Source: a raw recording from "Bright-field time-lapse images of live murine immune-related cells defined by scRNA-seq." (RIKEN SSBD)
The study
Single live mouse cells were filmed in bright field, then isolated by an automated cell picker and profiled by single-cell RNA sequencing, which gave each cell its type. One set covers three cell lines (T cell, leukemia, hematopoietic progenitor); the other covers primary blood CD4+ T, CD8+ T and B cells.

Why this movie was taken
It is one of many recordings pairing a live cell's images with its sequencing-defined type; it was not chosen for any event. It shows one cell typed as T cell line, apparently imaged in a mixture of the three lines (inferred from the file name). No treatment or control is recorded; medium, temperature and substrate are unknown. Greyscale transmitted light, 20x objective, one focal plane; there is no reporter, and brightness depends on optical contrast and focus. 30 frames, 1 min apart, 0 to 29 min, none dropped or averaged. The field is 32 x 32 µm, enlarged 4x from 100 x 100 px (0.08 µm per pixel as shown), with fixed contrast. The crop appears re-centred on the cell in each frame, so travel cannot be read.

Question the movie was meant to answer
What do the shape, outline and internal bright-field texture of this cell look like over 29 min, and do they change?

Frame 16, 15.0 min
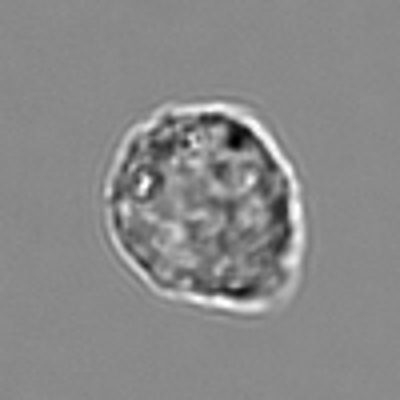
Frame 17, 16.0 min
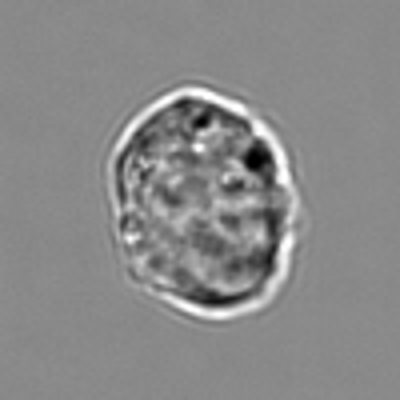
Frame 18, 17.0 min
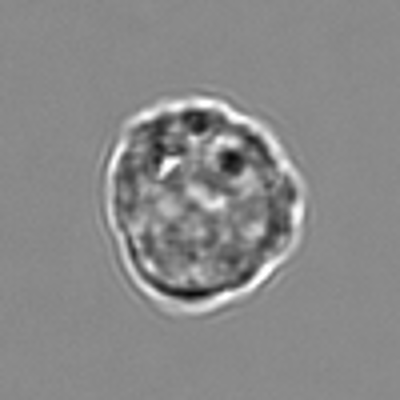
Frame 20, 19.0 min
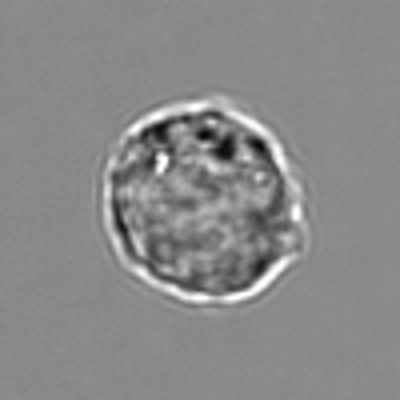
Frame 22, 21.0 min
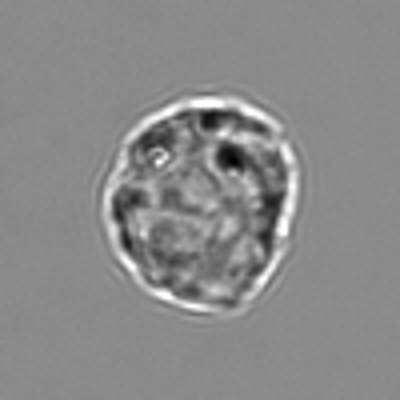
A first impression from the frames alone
The organelle pole makes one slow, reversing swing of roughly 40 degrees, hidden in the jittery minute-by-minute steps. The notes judge turns one minute at a time and mostly find unequal shifts. Read by eye over longer spans on the contact sheets, the three landmarks agree better. From 14 to 22 min all three advance in the same sense around the cell centre (roughly 20, 40 and 45 degrees). From 22 to 28 min all three return by a similar amount (roughly 40 to 50 degrees each). The return is the most coherent motion in the movie. A similar but less secure swing may occur earlier: the dark body and the bright left body advance together from 4 to about 8 min and have both turned back by 12 to 13 min. The cell may therefore be rocking as a whole about a fixed or weakly held point, with faster organelle shuffling on top. Known physics offers a passive alternative: a free sphere of about 8 µm radius in water should wander by some tens of degrees in several minutes through rotational Brownian motion. Two swings cannot establish a rhythm.

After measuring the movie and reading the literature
Organelle side of T cell swings and returns
In one T-cell-line cell, three marks inside the cell turned together by about 30 degrees and back over 14 minutes, but random turning could produce this, and it is unclear whether the whole cell or only its organelle-rich side turned.

First, what could not be settled. No fixed-cell control, faster film or z-stack is available, so the cause of the motion is untested. Whether the nucleus-side half turns is also unresolved: in this cell that test detects an imposed 15 degree turn in only 18 of 29 frame pairs. Nobody re-tracked the bodies blind.

In one cell, three internal bodies turned together and came back. From 14 to 22 min they advanced 26, 34 and 46 degrees, and by 28 min had returned 44, 48 and 37. With 3-frame averaging this falls to 22-30 and 22-44 degrees; the swing shared by all three is 31. Three choices of centre agree and the lines joining the bodies turn too, so crop re-centring did not produce it. Independent wandering seldom would (p = 0.0015-0.005), and the result survives leaving out any one body (p = 0.018-0.043) or the doubtful frames.

The reader's wording needs narrowing. The black body has two peaks, at 16 and 22 min, so this is not one slow arc, and the correlated one-minute steps do not hide it. The earlier swing rests on two bodies.

Did the whole cell turn? The opposite half correlates best at 0.75 of the landmark turn, but the interval runs from 0 to 1. This leans towards whole-cell turning without excluding organelles sliding round the nucleus. One focal plane shows only the projection, so tilting in z could distort the angles.

The size is unremarkable. Free rotational diffusion at the measured radius and an assumed viscosity predicts 12 degrees in 1 min and 34 in 8; the landmarks give 9.7 and 23. It yields such a reversal in 39% of runs. Less favourable results: shuffling the observed joint steps yields it in 7%, and free tumbling in 3-D keeps the bodies this near the focal plane in 11%. A settled, partly hindered cell may fit better. None of these rejects a random walk, and none proves one.

Of five other movies, one T cell (11_86) shows a larger slow swing: an external body went from 172 to 35 and back to about 170 degrees, an internal vesicle from 132 to 15 and then to 198 (hand-read positions). One HPC cell (6_9) has an attached particle shifting by a median of 72 degrees per minute, which thermal rotation of a cell that size does not explain. One T cell (6_27) hardly turns. Two could not be scored. So similar swinging is seen in 2 of 3 scorable T-line cells, including this one, and I claim nothing about T cells generally.

The nearest paper opened, PMC2808253, describes frequent turning of drug-treated migrating T cells. What remains new is a description, not a mechanism.

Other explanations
1. Whole cell turns (about 55% as the kind of motion; overlaps with the cause above). For: the half opposite the organelles correlates best at 0.75 of the landmark turn (bootstrap 5-95%: 0 to 1, n = 30 overlapping frame pairs), the organelle half at 1.0; in 11_86 an external body and an internal vesicle swing together (r = 0.84, 16 frames). Against: that interval includes no turn; by lag, predicted versus zero turn is 0.131/0.100, 0.125/0.136, 0.080/0.095; direct stepwise lower-half matching gave -59 and -84 deg, not a swing, although its peaks are near noise.
2. Organelle side slides round the nucleus (about 30%). For: only the organelle half clearly follows, but it contains the landmarks, so this is partly circular. Against: the lower half leans towards turning.
3. Active steering of a polarised cell (about 10%). T cells gather endo-lysosomes at the rear (PMC13503823). Travel was not readable.
4. Rocking under a restoring force or rhythm (about 5%). At most two swings, random-walk statistics not rejected.
5. Tracking error or choice of frames explains it all (about 5%). Against: leave-one-out and jitter tests. Not excluded: no blind second tracking.

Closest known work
Nearest opened: PMC2808253 (passages). Same: T cells whose polarity is unstable turn often. Differs: nocodazole-treated, migrating cells; landmark angles are not reported in the passages read. It cites Bornens 1989 on periodic cortical oscillation in lymphoblasts without microtubules (not opened).
PMC13503823 (passages). Same: endo-lysosomes on one side, measured as an angle about the centroid. Differs: CCL19-stimulated primary CD8+ T cells; no reversing swing in the passages read.
PMC3236752 (passages). Same: rotation of a single suspended cell. Differs: driven by a magnetic field.
PMC5349612 (abstract only). Rotation of rolling cells tracked label-free; driven by shear flow.
Left as new: only the description of an undriven back-and-forth turn of about 30 degrees in an untreated-as-recorded, rounded T-line cell; no new mechanism.

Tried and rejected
- Stepwise polar correlation as a rotation tracker: recovers an imposed 25 deg turn of the same frame, and steps of 8 deg or less in 6_27, but in this cell most peaks are near those of unrelated frames.
- Sensitivity of the lower-half test: with 15 deg imposed between consecutive frames, the imposed angle beats zero in 27 of 29 pairs in 6_27 but only 18 of 29 in this cell. Its negative results are weak.
- Fixed-pattern background shift to recover travel: peaks 0.17-0.32 with scattered shifts; inconclusive.
- Re-centring artefact and pure sideways shift: rejected.
- Could not be run: fixed or dead cells, faster imaging, z-stacks, blind re-tracking, and rhythm (too few swings).

